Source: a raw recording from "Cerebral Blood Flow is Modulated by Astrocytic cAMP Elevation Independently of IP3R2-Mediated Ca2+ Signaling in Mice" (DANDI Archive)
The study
The authors ask whether a rise in cAMP in mouse cortical astrocytes, which wrap the brain's blood vessels, changes vessel diameter, and whether that needs calcium release through IP3R2. Light-activated bPAC was used to raise cAMP; control mice, IP3R2 knockouts, startle and whisker stimulation serve as comparisons.

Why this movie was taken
It is one of several recordings with 30 s, 1 min or 2 min of whisker stimulation; this one had 1 min. Male C57BL/6j mouse, about 20 weeks; somatosensory cortex from above, one-photon macroscope, 560 nm excitation. Whether the mouse was awake, and whether bPAC was present, is not stated for this file. Astrocytes express Pink Flamindo, which brightens as cAMP rises; vessels are dark and single cells are not resolved. Left: fluorescence. Right: smoothed change from the first 40 s, -2% (black) to +2% (white), mid-grey none, with each pixel's slow trend removed, so slow real changes may be weakened. Blood volume, movement and bleaching also alter brightness; motion was not corrected. Raw rate 5 Hz; each frame averages 2 s of every 4 s, from 0 to 636 s. Stimulus start and spatial scale are not recorded. It may be uneventful.

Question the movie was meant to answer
Does astrocyte cAMP signal change during the recording with whisker stimulation, and if so when, where and in which direction?

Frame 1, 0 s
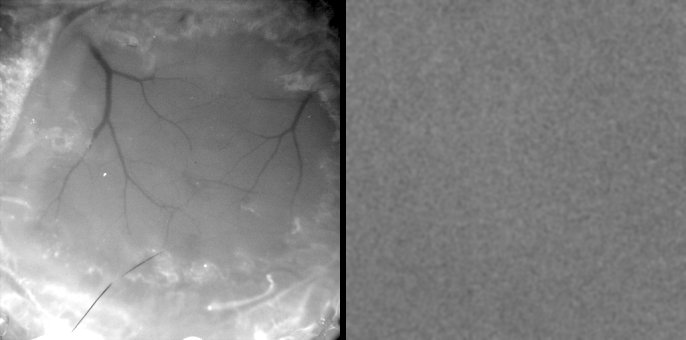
The cortical surface here is a mat of astrocytes whose endfeet wrap the vessels, and at this moment their cAMP sits at its reference level. The astrocytes' Pink Flamindo gives the tissue a diffuse glow, a pooled signal from many cells. Against it, blood-filled surface vessels stand out dark as two trees that enter from opposite sides of the window and taper toward each other; whether they are arteries or veins cannot be told from this frame.

In other work, whisker deflection drives barrel cortex neurons through the thalamus, and local arterioles dilate within seconds. Astrocytes can raise cAMP when noradrenaline, adenosine or other signals activate Gs-coupled receptors and adenylyl cyclase, typically over seconds to minutes. Noradrenaline released by arousal would probably act widely, whereas local neuronal activity should favour the barrel field. The experiment asks whether one minute of whisker stimulation produces either pattern.

The change map is almost uniformly mid-grey with only fine grain, so no patch of astrocytes departs from baseline, though this frame belongs to the period that defines that baseline. Haemoglobin absorbs strongly at 560 nm, so a later dimming could reflect extra blood rather than falling cAMP.

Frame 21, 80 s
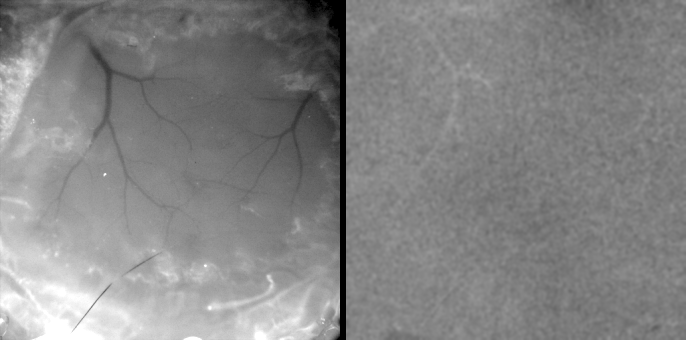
Blood supply to one area of cortex changes abruptly between 64 and 68 s, most likely because whisker stimulation has begun. By 68-72 s a broad patch between and below the two vessel trees is about 0.15% darker than its surroundings, while the trunk and branches of the larger tree brighten by about 0.2% and the smaller tree by less. At 80 s the patch is weaker and the larger tree's central branch has lost its bright line. The slight dimming at 52 s is not part of this: it covers the whole field and has partly recovered by 60 s.

In a second recording of this mouse the same tissue darkens and the same tree brightens at the same moment, so this is probably the active barrel field rather than chance. In other mice whisker stimulation raises haemoglobin in the active area and washes deoxyhaemoglobin out of its draining veins (PMC4517464). Added blood would dim the patch, and a vein carrying better-oxygenated blood would brighten, because oxyhaemoglobin absorbs less at 560 nm. That the tree is venous is still a guess; narrowing could also brighten it, and a local cAMP fall could add to the dimming.

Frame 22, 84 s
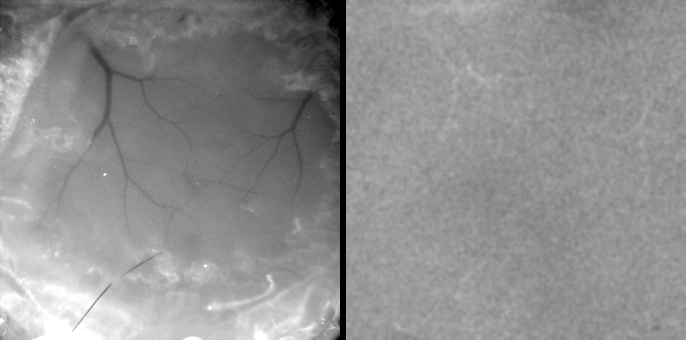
The active patch of cortex persists while the whole window brightens around it. Within 4 s brightness rises by about 0.3% everywhere, from baseline to slightly above, and the patch between and below the two vessel trees rises with its surroundings, so it looks fainter but keeps the contrast it had at 80 s. The local blood response is therefore continuing. The larger tree's trunk stands out less, its side branch stays bright, and a branch of the smaller tree shows a faint bright line, as expected if better-oxygenated blood is draining from the area.

The broad step needs another cause. The bright margins around the window rise at least as much as the cortex, which falling blood volume in the brain would not explain. An early, widespread cAMP rise in astrocytes, as arousal-released noradrenaline might produce, would brighten Pink Flamindo, but 4 s is fast: when noradrenaline fibres were driven in other work, astrocyte cAMP took 30-40 s to peak (PMC6981284). Unsteady illumination or detection is the simplest reading. Only a gradual build-up would favour cAMP.

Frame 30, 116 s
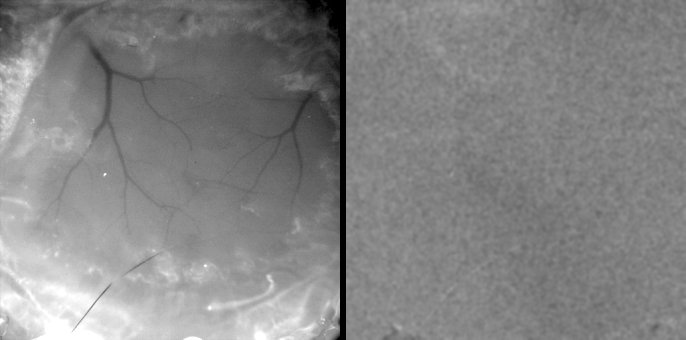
The active patch of cortex keeps its extra absorption through this interval, while the brightening of the whole window that began at 84 s ends. That brightening reaches 0.4-0.5% at 92 s, dips at 100 s, recovers at 104-108 s and is gone at 116 s, falling most in the last 4 s. Its abrupt start and end, shared by the window margins, suit an illumination or detection change better than cAMP, which in other work lasted tens of seconds and changed gradually (PMC6981284). A smaller cAMP rise beneath it remains possible: the five comparison recordings also brighten on average between 68 and 112 s, though their margins share the change.

The patch between and below the trees stays darker than its surroundings even at 116 s, when the broad signal has returned to baseline, so the two do not share a cause. A sustained patch is what extra blood in a barrel field would give while stimulation continues; locally lower cAMP is less likely.

The larger tree's bright lines have nearly faded by 100-104 s, return weakly along trunk and side branch at 108 s, and are faint by 112 s, so any oxygen surplus in that tree declines earlier than the patch.

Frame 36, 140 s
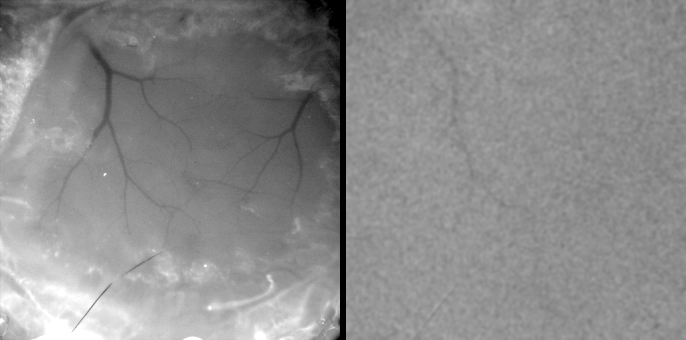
The local blood response ends and reverses. The dark patch is still clear at 124 s, about 60 s after it appeared, and has merged with its surroundings by 132 s. As it goes, the larger vessel tree darkens along its trunk and central branch: the line is clear by 128 s and deepest at 136-140 s, about 0.15% below baseline in the trunk. The central branch had been slightly dark for longer; the smaller tree shows no clear matching line.

This fits whisker stimulation stopping near 124 s. In the same mouse's two-minute recording, the patch lasts about twice as long and the same dark line appears a minute later, near 188 s. A venous tree would then carry less-oxygenated, more absorbing blood as flow settles below oxygen demand; widening of the vessel could also darken it. A cAMP fall confined to its endfeet is less likely. Slight movement leaves a line beside a fibre near the window edge, but the vessel darkens across its lumen rather than along one edge, so movement alone is unlikely.

Astrocyte cAMP shows no sustained change: the cortex brightens broadly by about 0.2-0.3% at 140 s, too recently to interpret.

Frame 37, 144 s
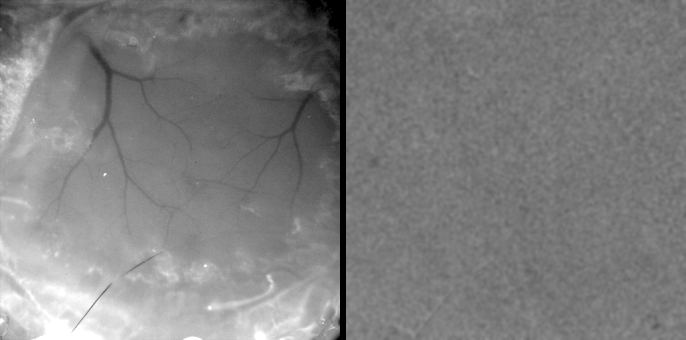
The astrocytes show no cAMP rise here: the broad brightening at 140 s is gone within 4 s, a fall of about 0.4% that leaves the cortex slightly below baseline. A cAMP signal would probably outlast a single time point, since phosphodiesterases usually need longer to clear it. The drop is about as large at the bright margins around the window as over the cortex, so unsteady illumination or detection explains it better than blood or cAMP.

The larger vessel tree is recovering but has not reached its reference: the dark line along its trunk and central branch is roughly half as deep as at 140 s and hard to see against the dimmer field. Because it follows the vessel and fades gradually while the whole field jumps, it is more likely a change in blood oxygenation or vessel width after activation than an illumination shift. The dark tissue patch has not returned, so the extra blood in the active area has cleared.

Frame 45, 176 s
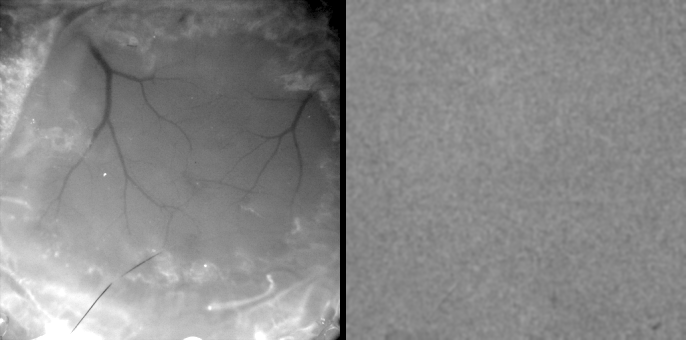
The larger vessel tree completes its recovery from the dark phase, while the astrocytes show no cAMP change that can be separated from the recording's own instability. The dark line along trunk and central branch is still faintly present at 148-152 s and gone by 156 s, so the vessel took roughly half a minute to return to its reference, a plausible time for oxygenation or vessel width to settle after activation. Later traces on that tree, a short bright line on the side branch at 156 s and a dark one at 172 s, are fleeting and could be slight movement.

The whole field returns to baseline at 148 s, falls about 0.2% below it at 156-160 s, rises at 164 s, stays level until 172 s and reaches about 0.2% above at 176 s. These steps are shared by the window margins and fit unsteady illumination or detection. Seen as one 16 s climb, the last part could be a tissue-wide cAMP rise, as arousal-released noradrenaline might cause, or falling blood volume, but it is less than half the 84-108 s brightening that reversed. At 176 s it looks marginally stronger around the larger tree, without the defined patch seen at 68-124 s.

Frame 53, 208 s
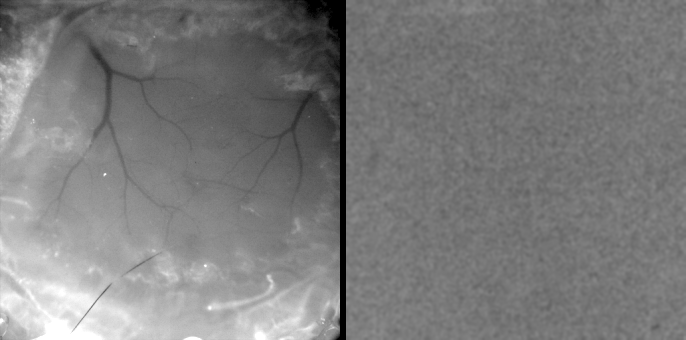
The astrocytes do not hold the gain in brightness reached at 176 s, so that climb no longer looks like accumulating cAMP. Pink Flamindo falls back to about baseline by 180 s, is about 0.1% above it at 188 s, and returns to near baseline at 192-196 s. The cortex then dims to about 0.1% below baseline at 204 s and 0.2% below at 208 s. Swings this quick, shared by the tissue and the margins of the window, fit unsteady illumination or detection better than repeated cAMP production and clearance.

The last dimming is more gradual. Extra blood or a small widespread cAMP fall could cause it, but it is no larger than the earlier swings, and no patch marks a barrel-field response.

The trunk of the larger vessel tree brightens at 196 s almost as strongly as at 72 s, but for a single time point, and without a dark tissue patch. The whole width of the vessel brightens rather than one edge, so a momentary narrowing or a pulse of better-oxygenated blood is more likely than movement. Sustained constriction, or a lasting cAMP rise in its endfeet, could not explain it.

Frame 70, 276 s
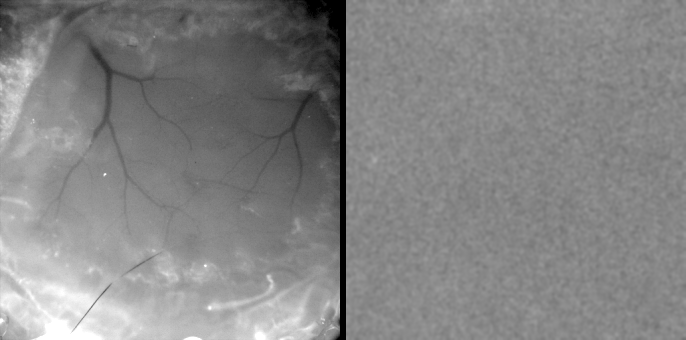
The astrocytes show no sustained or localised cAMP response over this interval. Pink Flamindo recovers from its low at 208 s to about baseline by 220 s, dips by about 0.1% near 236-240 s, and drifts up to only about 0.1% above baseline at 276 s. The tissue, the vessels and the window margins share these shifts, which are smaller than the earlier swings. The quick recovery means the dimming at 208 s was not the start of a lasting cAMP fall or blood-volume increase. The final drift could be weak, widespread cAMP or less blood, but unsteady illumination still explains it as well.

The larger vessel tree shows a few dark specks near its trunk and first branch at 252 s and a short bright line on its upper trunk at 264-268 s. Opposite signs within seconds suggest slight movement or small fluctuations in the vessel; no lasting dilation or constriction is evident. One tiny spot at the window's margin stays faintly bright from 240 to 276 s. It lies away from the main vessel trunks and is probably a local tissue or optical change; it is far too small for a barrel-field response.

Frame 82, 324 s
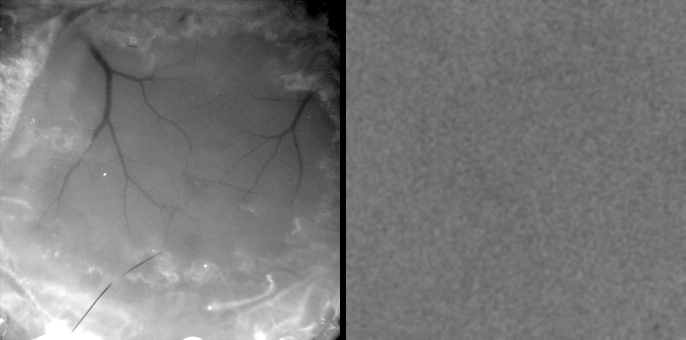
The astrocytes again fail to hold a raised signal, so the brightening at 276 s was not the start of a lasting cAMP rise. Pink Flamindo stays slightly above baseline, peaks at about 0.2% at 292 s, drops back within 4 s, is near or just below baseline at 308-320 s and falls to about 0.25% below it at 324 s, nearly all of that in the last 4 s. A decline made of single steps does not resemble phosphodiesterases gradually clearing cAMP. The window margins dim along with the cortex, and the low resembles the one at 208 s, which recovered, so unsteady illumination or detection remains the simplest reading.

Around 316-324 s the tissue beside and below the larger tree's central branch looks marginally darker than its surroundings. Slightly more blood there is possible, but the difference is close to the grain and much weaker than the patch at 68-124 s. The larger tree's trunk is slightly brighter than its surroundings from about 300 to 316 s, by at most 0.1%. Together they could be a weak spontaneous version of the earlier blood response, but neither is clear enough to establish dilation or constriction.

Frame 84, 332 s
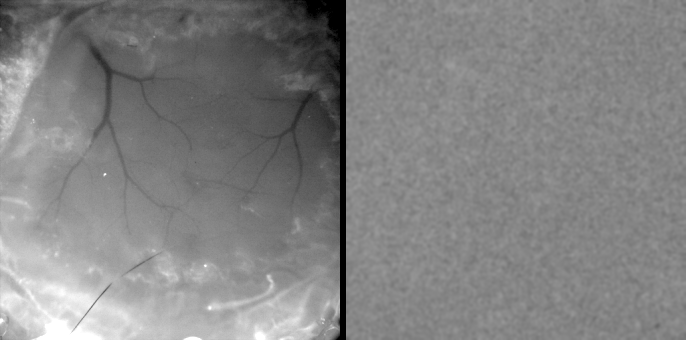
The astrocytes show no lasting cAMP fall: the dimming at 324 s reverses within 8 s, with Pink Flamindo near baseline at 328 s and slightly above it at 332 s. The whole field takes part, including the window margins. A tissue-wide rebound in cAMP would probably build more slowly, so unsteady illumination or detection remains the simplest explanation. A quick loss of extra blood could also brighten the cortex, but it would not readily explain a similar change at the margins.

The gain looks marginally larger around the larger vessel tree than toward the lower margin, and a faint bright spot appears near its first side branch at 332 s. Both are close to the grain, so neither establishes local constriction or cAMP rising in endfeet. The slightly darker tissue beside the central branch at 324 s has blended into its surroundings, which weakens the suggestion of extra blood there. No patch resembles a barrel-field response.

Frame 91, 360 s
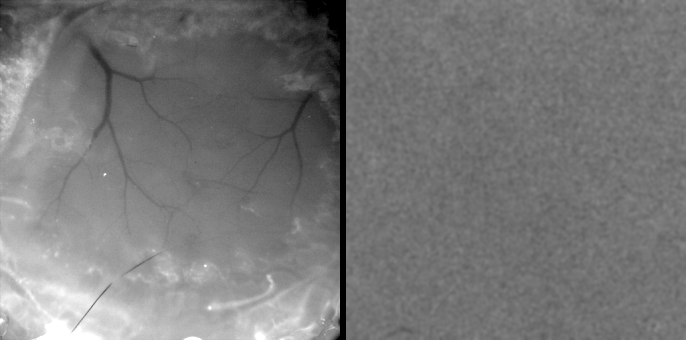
The astrocytes hold near or slightly above their cAMP reference from 332 to 356 s, then Pink Flamindo drops to a few tenths of a percent below it at 360 s. Almost all of that fall comes in the last 4 s. Phosphodiesterases clearing cAMP across the whole cortex would probably produce a slower decline, and the window margins dim too, so an illumination or detection step remains the simplest reading. A faint dark curved line appears at the bright lower margin at 360 s, suggesting slight movement at the same moment.

The tissue around the larger vessel tree's central branch looks marginally darker than that toward the upper margin. A sudden rise in blood volume, for instance if the animal moved or was aroused, could add to the dimming, but neither tree shows a clear line of dilation. Only if the low persists, or a patch emerges, would blood or a real cAMP fall gain support; the similar lows at 208 and 324 s both recovered.

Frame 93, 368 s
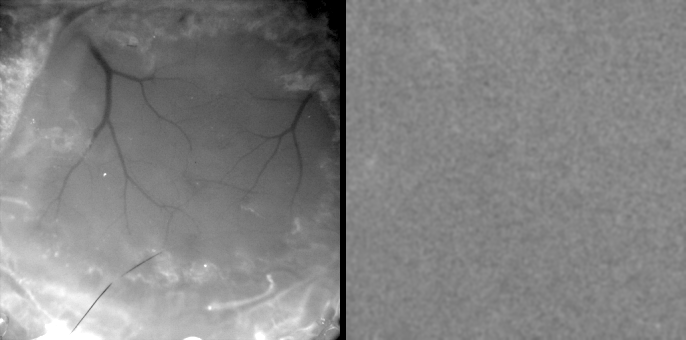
The astrocytes show no lasting cAMP fall: the low that began at 360 s deepens slightly at 364 s, then reverses within 4 s, leaving Pink Flamindo at or just above its reference at 368 s. Tissue, vessels and window margins all step up together. Resynthesis of cAMP across the whole cortex would probably take longer, and a sudden loss of blood volume would not readily brighten the margins equally, so unsteady illumination or detection remains the simplest reading, as for the lows at 208 and 324 s.

The darker tissue suspected around the larger tree's central branch at 360 s does not develop into a distinct patch, so it gives no support for local extra blood or a barrel-field response. Faint bright flecks near that tree's upper trunk and at the nearby margin at 364-368 s are close to the grain and probably reflect slight movement; neither tree shows a clear line of dilation or constriction.

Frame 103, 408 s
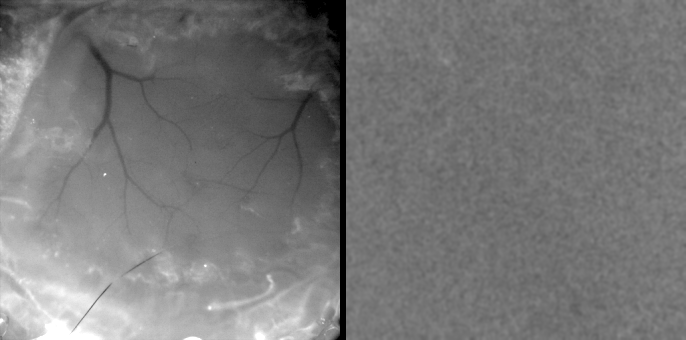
The astrocytes again fail to hold a raised signal. Pink Flamindo stays slightly above its reference from 376 to 392 s, is at it by 400 s, then drops by about 0.2% within 4 s and ends about 0.2% below at 408 s. The early part is slow enough for phosphodiesterases clearing cAMP, or for blood volume rising across the cortex, but most of the low comes in one step. The window margins dim too, and the low resembles those at 208, 324 and 360-364 s, which all recovered, so unsteady illumination or detection remains the simplest reading.

The larger vessel tree shows a faint bright line near its first side branch at 380 s, gone by 388 s, and a clearer one on its upper trunk at 404 s, fading at 408 s. Brief narrowing, better-oxygenated blood or slight movement could produce these; cAMP rising in its endfeet should last longer. A weak bright area at the lower margin from 376 to 388 s also fades, and its place beside the bright edge tissue argues against a barrel-field response. No defined patch marks locally active cortex.

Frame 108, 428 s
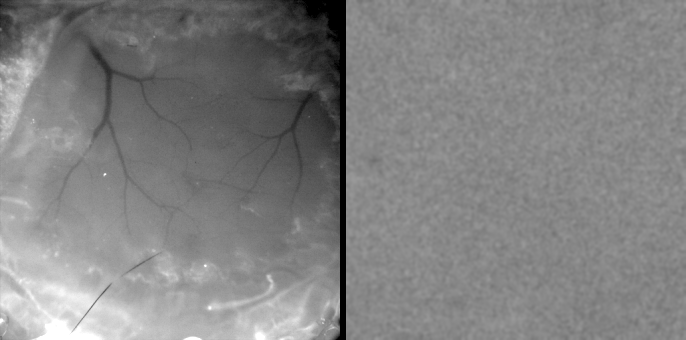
The astrocytes show no lasting cAMP fall: Pink Flamindo recovers from its 408 s low to just below its reference at 412 s, stays near there through 424 s, then steps to about 0.15% above it at 428 s. That last step takes only 4 s and lifts cortex, vessels and window margins together. New cAMP made by adenylyl cyclase would probably build more gradually and would not favour such a uniform jump, so unsteady illumination or detection remains the simplest reading. Less blood in the cortex, or a small widespread cAMP rise, would gain support only if the brightening persists.

One tiny spot at the window's margin, beyond the larger tree's outer branch, is faintly dark by about 416 s and still dark at 428 s, with a short dark streak near it at 416 s. It is the same spot that was faintly bright at 240-276 s, so it changes sign without lasting; slight movement or an optical change is likelier than cAMP, and it is far too small for a barrel-field response. Neither vessel tree shows a clear line of dilation or constriction.

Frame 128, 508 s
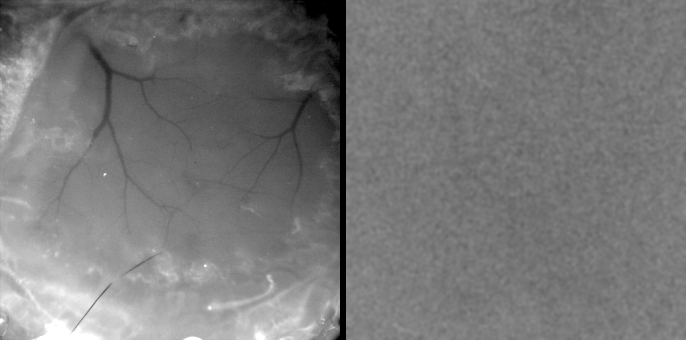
The astrocytes again fail to hold a raised cAMP signal, so the step up at 428 s was not the start of a lasting response. Pink Flamindo is about 0.15% above its reference at 440 s, a little lower at 452-460 s, back up at 464-480 s, then falls through baseline at 496 s to nearly 0.2% below it at 508 s. By then the cortex has dimmed about twice as much as the window margins, so drifting illumination or detection cannot explain all of it. A modest, broad rise in blood volume is the likelier addition; phosphodiesterases slowly clearing cAMP would also fit, and brightness alone cannot separate them. The darker tissue has no clear border and lacks the bright vessel lines of the 68 s response.

The larger vessel tree shows a faint bright line along its upper trunk and first side branch at 456 s and again weakly near 476-484 s. By 496-504 s the upper trunk is slightly darker than its surroundings, with only a trace of brightness on the side branch. This reversal could reflect small fluctuations in vessel width or oxygenation, but slight movement is possible too, since a faint line also appears beside the fibre at 468 s. The dark margin spot has faded.

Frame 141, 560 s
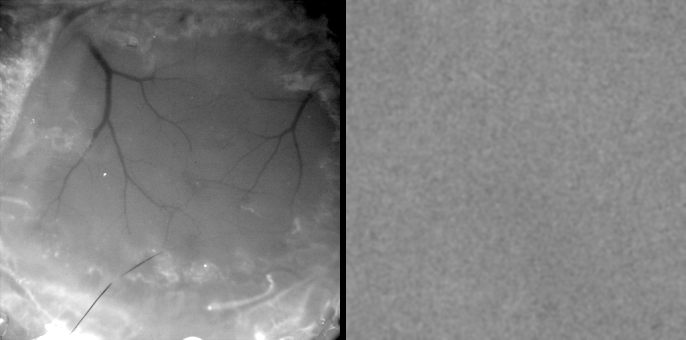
The astrocytes show no sustained cAMP change over this interval. Pink Flamindo recovers from its 508 s low to about its reference by 524 s, then drops by about 0.3% within 4 s to the deepest low of the recording at 532-536 s. It is back to about 0.1% below by 540 s and ends about 0.2% above at 560 s. The window margins take part in these steps, so unsteady illumination or detection remains the simplest reading. The cortex is slightly darker than the margins at 512-524 s and again at 532-536 s, so a small rise in blood volume may contribute. The final rise would support cAMP or less blood only if it persists.

The larger vessel tree's upper trunk shows a faint dark line from about 516 s that is still present at 524-528 s and gone by 532 s, with another brief one at 556 s. Slightly less oxygenated blood or widening of the vessel could cause it. A bright line at the lower margin at 516 s keeps slight movement possible. The darker cortex has no defined border, so it does not establish a barrel-field response.

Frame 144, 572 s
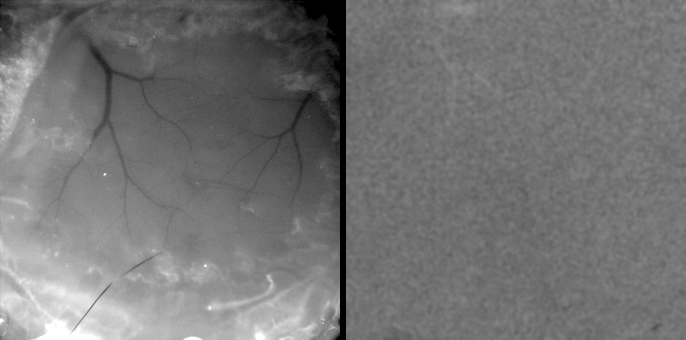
The astrocytes do not hold the gain seen at 560 s: Pink Flamindo stays slightly above its reference through 568 s, then drops a few tenths of a percent below it at 572 s. A fall this wide within 4 s is faster than phosphodiesterases would be expected to clear cAMP, and much of the margin dims too, so an illumination or detection step probably accounts for most of it.

Blood may contribute this time. The larger vessel tree brightens faintly along its upper trunk and first side branch from 564 s, before the tissue dims, and at 572 s the central and lower cortex looks marginally darker than the upper part. That weakly recalls 68 s, so narrowing or better-oxygenated blood in that tree, with more blood in the tissue, is possible. However, a bright patch at the upper margin and a dark streak at the lower corner accompany these lines, which favours slight movement. No defined patch marks a barrel-field response.

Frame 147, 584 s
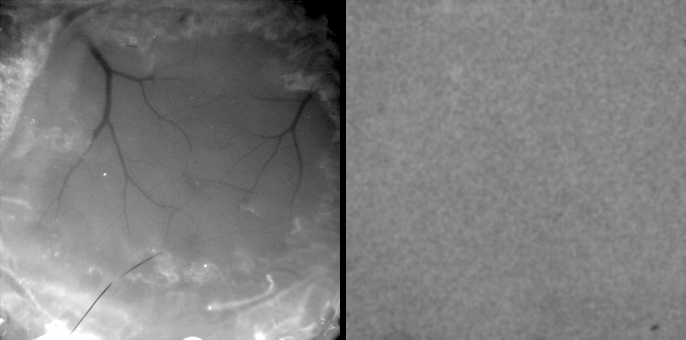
The astrocytes show no lasting cAMP fall: Pink Flamindo stays low at 576 s, is just below its reference by 580 s and ends only about 0.1% above it at 584 s. Most of the window and its margins recover together within 8 s, faster than new cAMP would be expected to build across the cortex, so unsteady illumination or detection still explains most of it.

The larger vessel tree's first side branch keeps a faint bright segment through 576 and 580 s, after the trunk line has faded; by 584 s only a vague spot remains near its origin. Brief narrowing or better-oxygenated blood could do this, but slight movement remains as likely, since the dark streak at the lower corner persists. The darker central cortex evens out by 584 s, so any extra blood there was short-lived. The lower margin gains slightly less than the cortex, which is too weak a difference to indicate cAMP, and no patch marks a barrel-field response.

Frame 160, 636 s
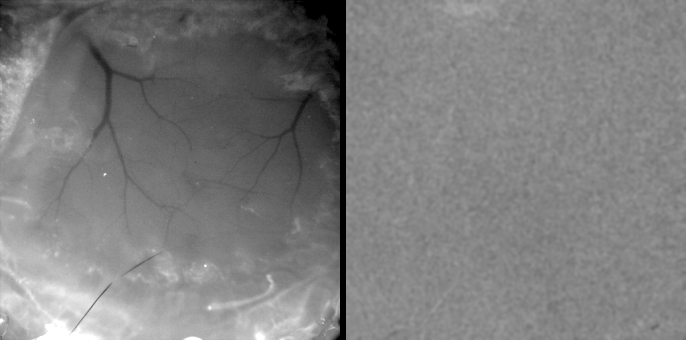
The astrocytes end the recording without a sustained or localised cAMP response. Pink Flamindo is nearly 0.2% above its reference at 588-596 s, dips just below it at 604 s, then jumps by 0.3% within 4 s at 616 s, stays high to 624 s and is back near reference at 628-636 s. That late rise is the largest since 84-108 s, but it starts and ends in single steps shared by cortex and margins, so unsteady illumination or detection remains the simplest reading.

A small patch at the upper margin turns brighter by 600 s and persists to 636 s. It outlasts the whole-field swings, but it lies in edge tissue beyond the vessel trees, where slight movement or an optical change is likelier than cAMP. A faint line along the fibre at 628-636 s also suggests movement. The larger tree shows a short dark line on its upper trunk at 616 s and traces of brightening at 592 and 636 s, too weak to establish a change in width.

Across the movie, the clear response is the tissue patch at 68-124 s, with vessel brightening at its start and darkening after its end. That sequence fits whisker-evoked blood flow better than cAMP; a small or slow cAMP change could be hidden by the detrending.

